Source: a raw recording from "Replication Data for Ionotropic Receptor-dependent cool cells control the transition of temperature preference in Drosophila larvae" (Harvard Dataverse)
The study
The authors ask how temperature-sensing neurons contribute to temperature preference at different stages of Drosophila larval life, using behaviour, optogenetics, antibody staining and calcium imaging.

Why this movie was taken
It is one of 21 calcium recordings made to compare dorsal organ cool cells (DOCCs) at 72 and 120 h after egg laying. This is a live 72 h larva (early third instar), Ir21a-Gal4;UAS-GCaMP6m, held in PBS between slide and coverslip; the head is in view. There are three DOCCs per side, each with a cell body and a "dendrite bulb"; not all need be visible, and nothing is labelled in the frames. Grey is GCaMP6m fluorescence (brighter when calcium rises) plus background, probably autofluorescence. Each frame is a maximum projection of a confocal z-stack, so depth is lost; 87 frames, 2.45 s apart, 0 to 210.3 s, 0.298 µm per pixel. Nominal protocol: about 26 °C for 30 s, then cooling towards 14 °C at 30-60, 90-120 and 150-180 s (about frames 13-26, 38-50, 62-75), each followed by 30 s of rewarming. The actual temperature trace is unknown and may be offset by several seconds. There is slight blurring, fixed contrast and no motion correction; movement or focus shifts can also change brightness.

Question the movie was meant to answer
Does DOCC fluorescence change during the temperature cycles, and if so when, where and how repeatably?

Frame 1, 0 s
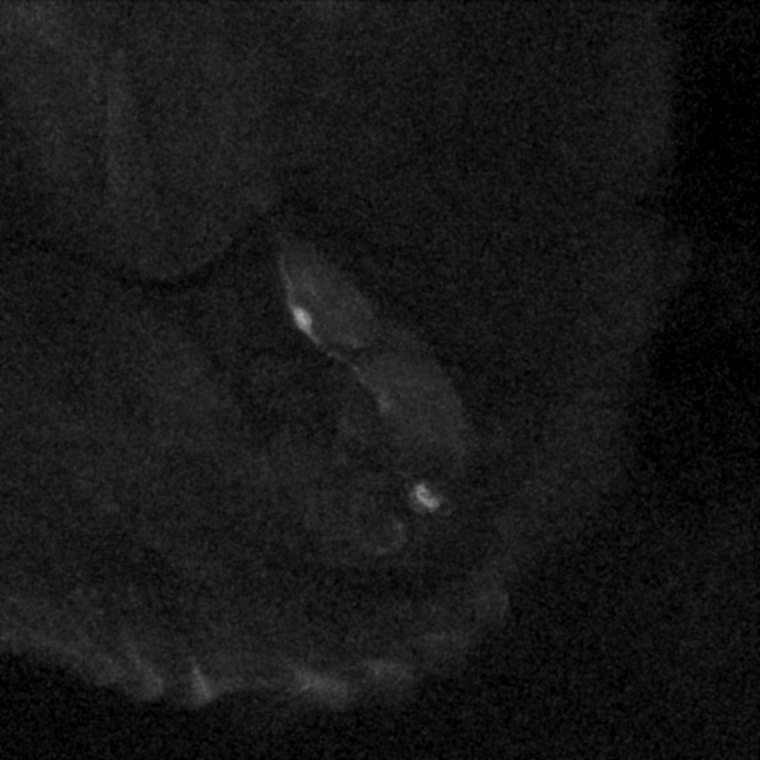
The dorsal organ, a sensory organ at the front of the larval head, houses three cool cells on each side. Each has a soma in the organ's ganglion, a dendrite ending in a lamellated bulb inside the organ rather than at the surface (PMC12169854), and an axon to the brain. Other work shows that these cells need Ir21a, Ir25a and Ir93a to detect cooling, and separates two A-type cells from one slower B-type cell, activated near 32 and 26 °C on a falling ramp (PMC11459462). Ir21a-Gal4 drives GCaMP6m here, so three cooling cycles will test whether this 72 h larva's cells respond, and how repeatably.

At nominally 26 °C, before the first cooling, one soma is already visible on the flank of a faint oval mass, probably the ganglion. An A-type cell could be partly active at this temperature, but one frame cannot separate resting calcium from reporter amount. A thin dendrite runs toward the head tip and ends midway in a faint spot, probably its bulb. The brighter structure farther forward lies beyond that ending and is probably autofluorescent cuticle of the organ's olfactory dome. Not all three cells can be resolved.

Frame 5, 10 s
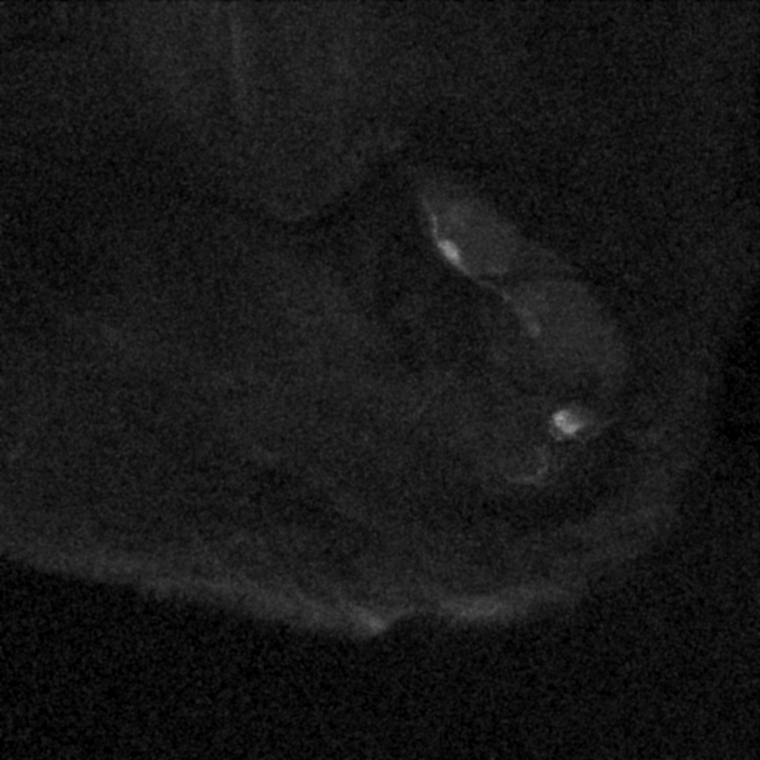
The cool cells show no calcium rise during this nominally warm baseline, as expected if cooling has not begun. The visible soma in fact drifts down by roughly a fifth of its signal, while the faint spot at the end of its dendrite holds steady; this may be calcium settling or simply tilt, since the head moves at the same time. Its steady signal does not mean a silent cell: GCaMP6m is too slow to resolve individual spikes.

What changes most is the position of the head. Soma, dendrite and surrounding tissue shift together, with the largest step, about 27 µm, between 7 and 10 s, so the larva is probably contracting its body-wall muscles against the coverslip, though passive slipping is possible. A thin process leaving the soma away from the head tip is probably the axon heading for the brain. The bright forward structure flickers in shape and a faint ring beside it comes and goes without any change in the neuron, as expected of the cuticle of the dorsal organ's dome and probably the terminal organ. Such movement can mimic a calcium change, so a real response should outlast it and follow temperature.

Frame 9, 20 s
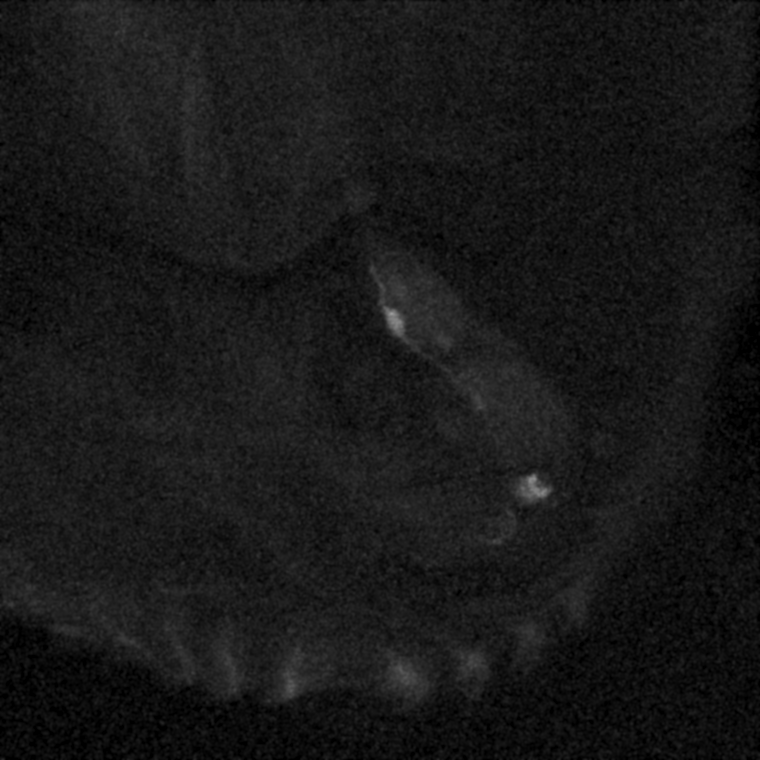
The cool cells still show no calcium response, as expected before the first nominal cooling. The visible soma holds a steady level and the faint bulb at the end of its dendrite does not brighten. The dendrite fades at 17 s and reappears by 20 s, more likely because the process tilted out of the imaged depth than because its calcium fell. Farther forward, the dome's cuticle keeps changing shape between a compact patch and a curved cluster, as a rigid structure would when tilted.

The larva's body wall is the active part. The cuticle at the head margin, smooth at 10 s, is ridged by 12 s, and the ridges become more distinct by 17 s while the head shifts, most between 17 and 20 s, by about 21 µm. Muscle contraction is probably buckling the flexible head cuticle, although rotation could bring existing ridges into view. This ridging makes active movement likelier than passive slipping. The soma, its bulb and the dome keep nearly the same separation, so the dorsal organ is mostly carried along rather than stretched.

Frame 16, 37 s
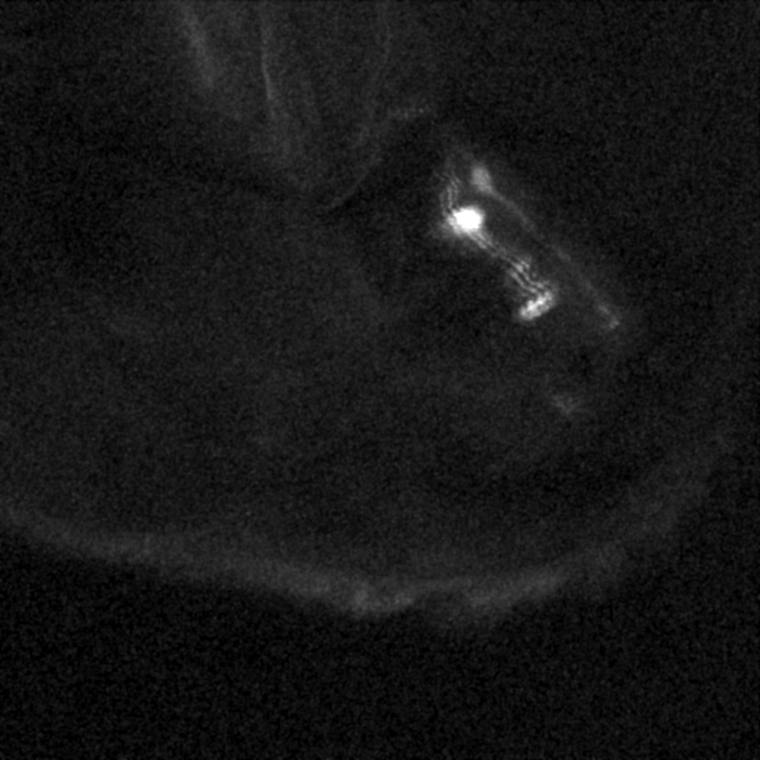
Two cool cells now respond with a strong calcium rise, close to the nominal start of the first cooling. At 29 s the first cell's soma is still within its earlier range; by 32 s it is saturated, with its axon and dendrite clearly brighter, while its bulb is only just rising and becomes intense by 34-37 s. Cooling has probably activated the Ir21a/Ir25a/Ir93a-dependent pathway. The late bulb is unexpected if transduction starts there, but slices of each stack are taken at different moments, so this is not proof of where calcium entered first.

A second soma emerges at 32 s with its own dendrite but stays dimmer, through weaker calcium, less reporter or depth; no third cell is resolved.

The head also moves considerably, so the repeated parallel lines are probably single processes displaced between z-slices. Movement alone poorly explains a rise within one frame, 29 to 32 s, when the organ shifts less than 2 µm, and surrounding tissue stays dim. The forward dome dims at the same time, so the imaged depth has shifted too, but it would not raise one soma several-fold beside an unchanged ganglion.

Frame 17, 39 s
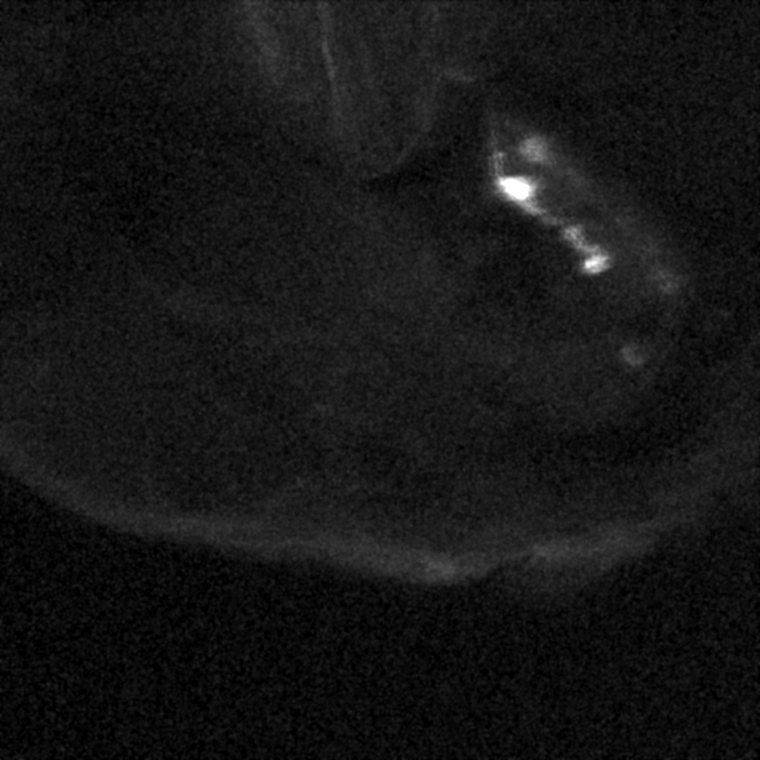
The first cool cell holds its high calcium through this interval, as expected if cooling continues and keeps its transduction channels open. Its soma, dendrite and terminal bulb stay bright while the head makes another large shift, so the response outlasts the movement. The soma is saturated, so I cannot tell whether calcium is still climbing or has reached a plateau.

The repeated lines along its dendrite largely merge into one process, supporting the view that they were displaced copies. A bright patch just behind the bulb could be a local swelling, leftover displacement or another cell's bulb. Soma and bulb keep nearly the same separation, so the organ is carried along rather than stretched.

The second cell's soma remains visible but broader and softer, and its dendrite fades to a faint tip, probably its bulb. Loss of focus explains this better than a calcium fall, though a modest decline cannot be excluded.

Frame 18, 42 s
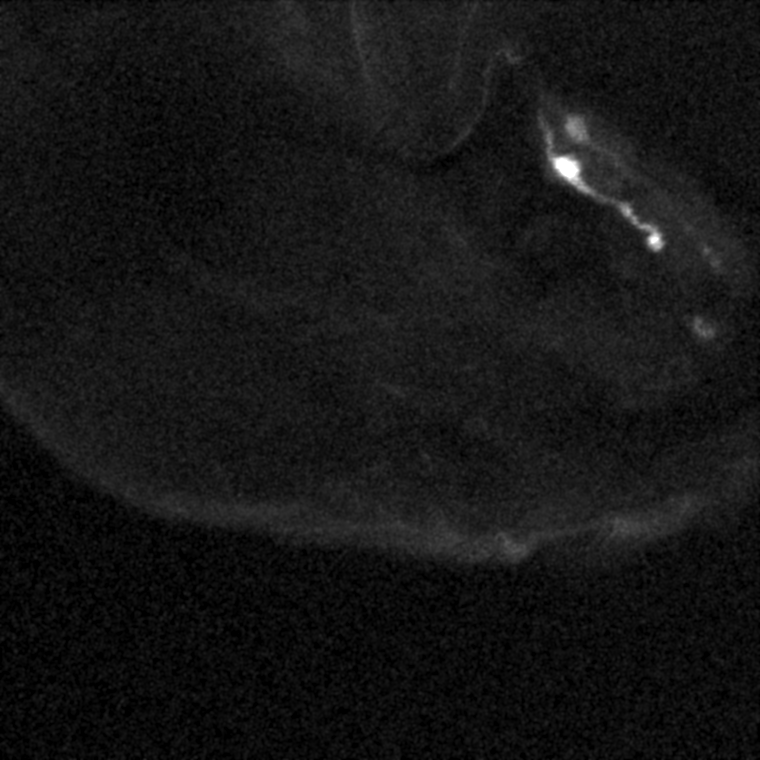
The first cool cell is still holding its high calcium about 10 s into its response, which suggests that cooling continues to drive it. Its soma remains saturated, and its axon, dendrite and bulb all stay bright. The soma's bright area is slightly smaller than at 39 s, but because every process has sharpened too, this probably reflects less motion smear rather than falling calcium.

The steadier view resolves the cell's anatomy. One axon leaves the back of the soma, and one continuous dendrite runs forward to a compact bulb. The patch behind the bulb is now a narrow, kinked, slightly beaded stretch of this dendrite, so it was mostly displacement and need not be another cell's bulb.

The second cell's soma is compact again, with a faint dendrite leaving it and small spots near its probable tip. This supports blur, not calcium loss, as the cause of its softening at 39 s. It remains much dimmer than the first. The head has moved again, carrying the organ along with little stretch.

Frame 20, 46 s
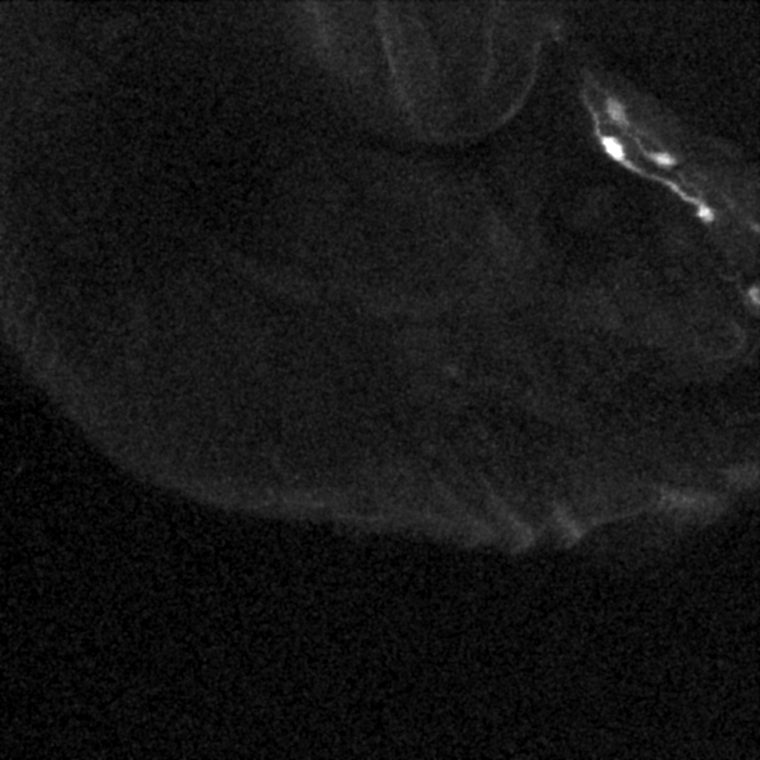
A third cool cell now joins the response, so all three cells on this side are in view. It first shows as a faint elongated body at 44 s and is a bright spindle by 46 s, lying between the other two cells' dendrites and nearer the head tip than either soma. A thin process, probably its axon, runs back toward the first soma and axon, while only a hint of a process leads forward, so its dendrite and bulb remain unconfirmed.

It brightens about 12-14 s after the others. Between 44 and 46 s its signal above background rises more than fivefold while the organ moves only about 2 µm and the second soma hardly changes, so a late calcium rise is more probable than tilt, although deeper outlines and cuticle folds also come into view. In other work the B-type cool cell has the most anterior soma and responds more slowly than the A-type pair (PMC11459462), so this is probably the B-type cell.

The first cell's soma, axon, dendrite and bulb remain bright, consistent with continued cooling. Its soma-to-bulb distance is unchanged. The second soma shows no clear change, and its probable tip has moved to the edge of view.

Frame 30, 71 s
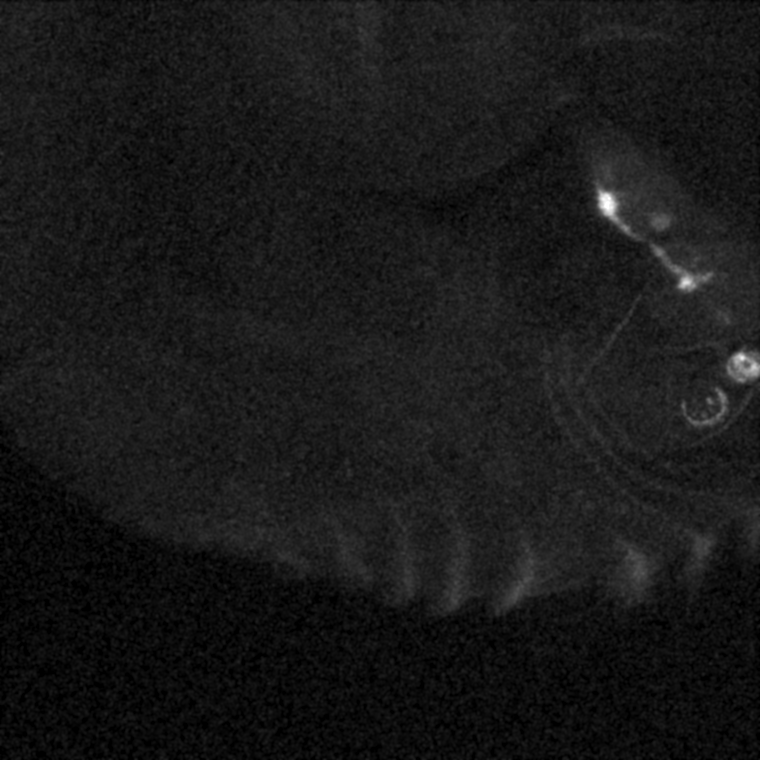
The cool cells' calcium begins to fall several seconds after the nominal start of rewarming. Through 59 s the first and third cells stay bright, suggesting that cooling still drives them, and at 64-66 s the third soma and the first bulb are only slightly weaker. Between 66 and 71 s the third soma loses most of its signal, the second sinks into the ganglion's glow and the first cell's axon fades, while the first soma is only just leaving saturation. Warming probably closes their transduction channels, and pumps and exchangers then clear calcium. However, the head moves sharply over these frames and surface cuticle comes into view, so a depth shift may explain part of the loss, especially of the second soma and the axon.

By 51 s, a wavy dendrite runs from the third soma to a bulb beside the first cell's, confirming it as a neuron. The structure ahead of the bulbs is now a sharp cuticular ring, probably the dorsal organ's dome, and a second ring holding small dots is probably the terminal organ.

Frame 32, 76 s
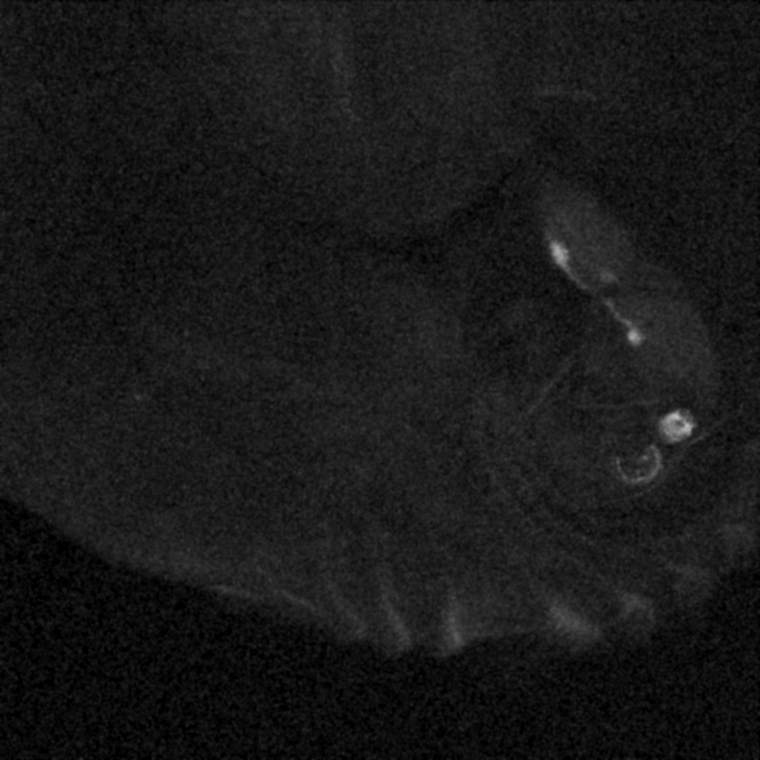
The cool cells' calcium is now clearly falling, as expected if rewarming has removed their cold drive. The first cell's soma, intensely bright at 71 s, is dimmer at 73 s and dimmer again at 76 s, and its dendrite and bulb fade with it. The decline therefore involves the whole neuron, probably because calcium entry drops while pumps and exchangers clear what remains.

This strengthens the case for the fall reported at 71 s. The head keeps moving, but the dendrite stays thin and sharp, soma-to-bulb distance is unchanged and the nearby cuticular ring stays bright, so lost focus is unlikely to explain it all. Depth may still contribute, since the ring lies elsewhere.

The third soma fades to a faint spot, and the short extension beside the first bulb, perhaps the third cell's bulb, is gone by 73 s. The second cell is not resolved. The first soma remains visible, so its return to baseline is not established.

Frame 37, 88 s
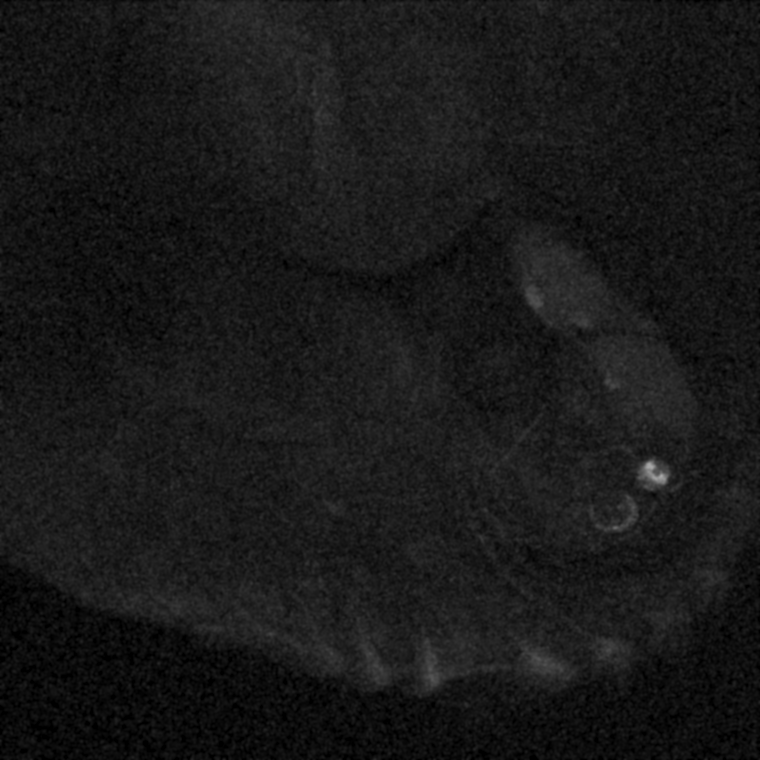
The cool cells continue to shut down through nominal rewarming, and the first cell's calcium is now low. Its soma dims step by step to a faint patch, losing about half its remaining signal every 5 s; its dendrite is lost from view by about 83 s, and its bulb fades to a barely visible spot by 88 s. In other neurons GCaMP6m signal decays within a second or so of calcium falling, so this slower fade probably follows gradual warming, dwindling calcium entry and clearance by pumps and exchangers.

The ganglion's own faint glow keeps its outline and brightness around the dimming soma, a more local control than the still-bright cuticular ring, so defocus is now a weaker explanation. The head keeps drifting, but soma-to-bulb distance barely changes.

The third soma persists only as a faint patch, and the second remains unresolved. The first soma now stands above the ganglion's glow by only about a third or less of what it did before the first cooling, although that glow has changed little. Warming has therefore probably pushed its calcium below the starting level, with tilt a lesser doubt. The cells enter the second nominal cooling with little signal, so a new rise should stand out.

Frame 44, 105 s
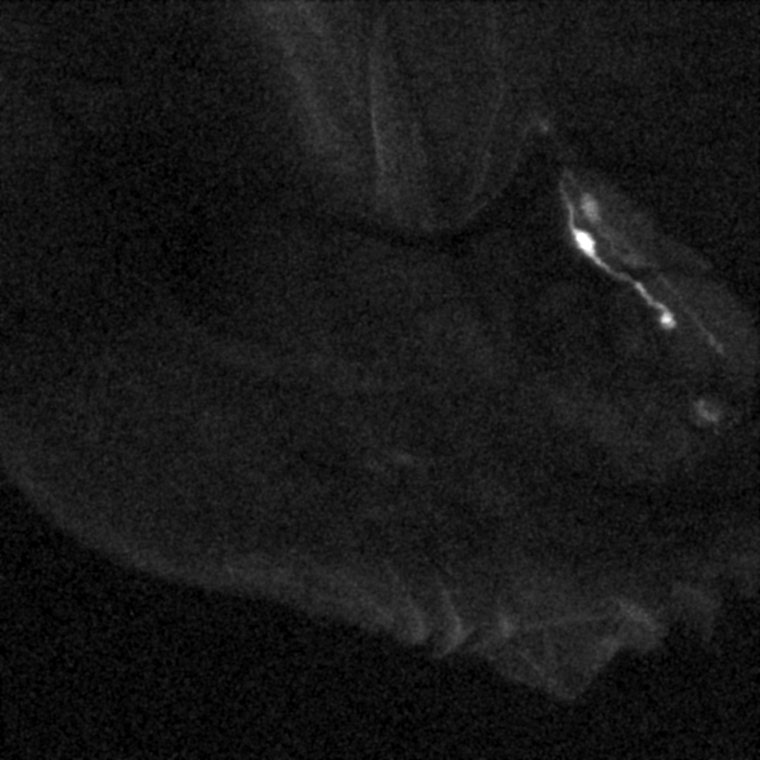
The cool cells respond again, so the first cycle was not a one-off. The first cell's calcium is still low at 95 s. By 98 s its soma and axon have brightened together, while its dendrite and bulb stay faint. By 100 s the soma is saturated and the whole neuron is lit, with the bulb brightening strongly by 103 s. Cooling has probably reopened the transduction channels. The bulb again lags soma and axon by about one frame; spikes loading the soma and axon could do this, but z-slices taken at different moments could also produce the order.

The second soma reappears by 100 s, again dimmer, and its long dendrite is clear by 103 s. The third cell is not resolved.

Onset falls 5-8 s after nominal cooling, later than in the first cycle, perhaps because the actual temperature lagged or because the cell started from a lower level. The forward dome dims from 93 s, before the neurons brighten, so a depth shift, possibly thermal, precedes the response. It could help reveal the second cell, but it had nearly settled by 98 s and poorly explains such a large rise in the first while the ganglion's glow barely changes.

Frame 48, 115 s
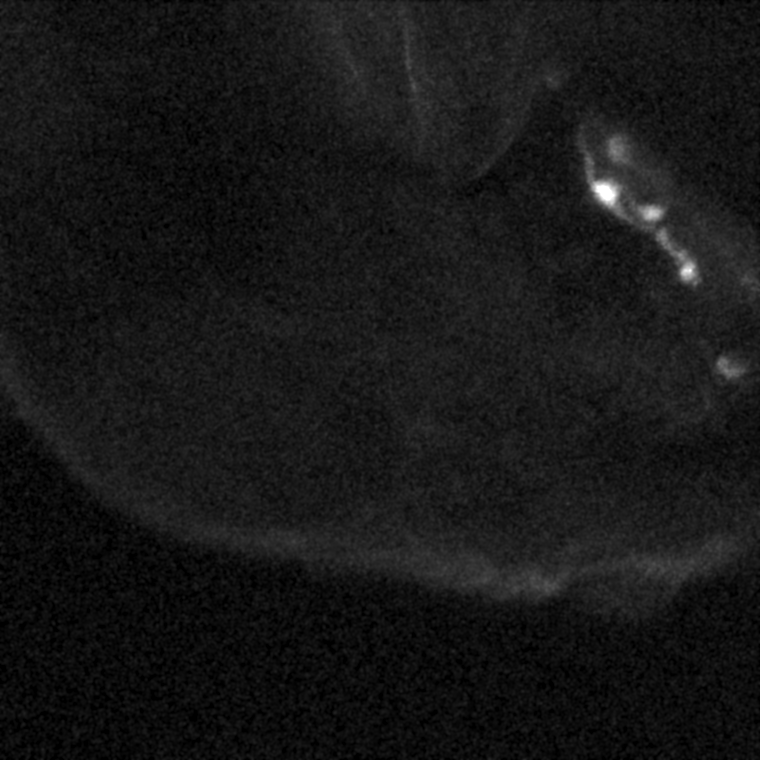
The third cool cell joins the second response several seconds after the others, so the cells differ in temperature threshold or response speed. At 105 s its position shows only a faint trace. By 108 s its soma and axon are distinct, and by 110 s the soma is brighter still; it then holds near that level through 115 s. Its dendrite emerges beside the first cell's, with the tips of both close together by 110 s.

The organ moves less than 1 µm between 105 and 108 s, the other two somata and the cuticle of the dome look nearly unchanged, and the third soma alone brightens many-fold above background. A real calcium rise explains this far better than tilt. Its anterior soma, short dendrite and late entry, now seen in both cycles, match the B-type cool cell, which in other work needs a lower temperature than the A-type cells (PMC11459462).

The first cell stays saturated and the second soma steady but dim, consistent with continued cooling. At 115 s the head shifts sharply and the processes soften or fade, probably from blur and depth change rather than calcium loss.

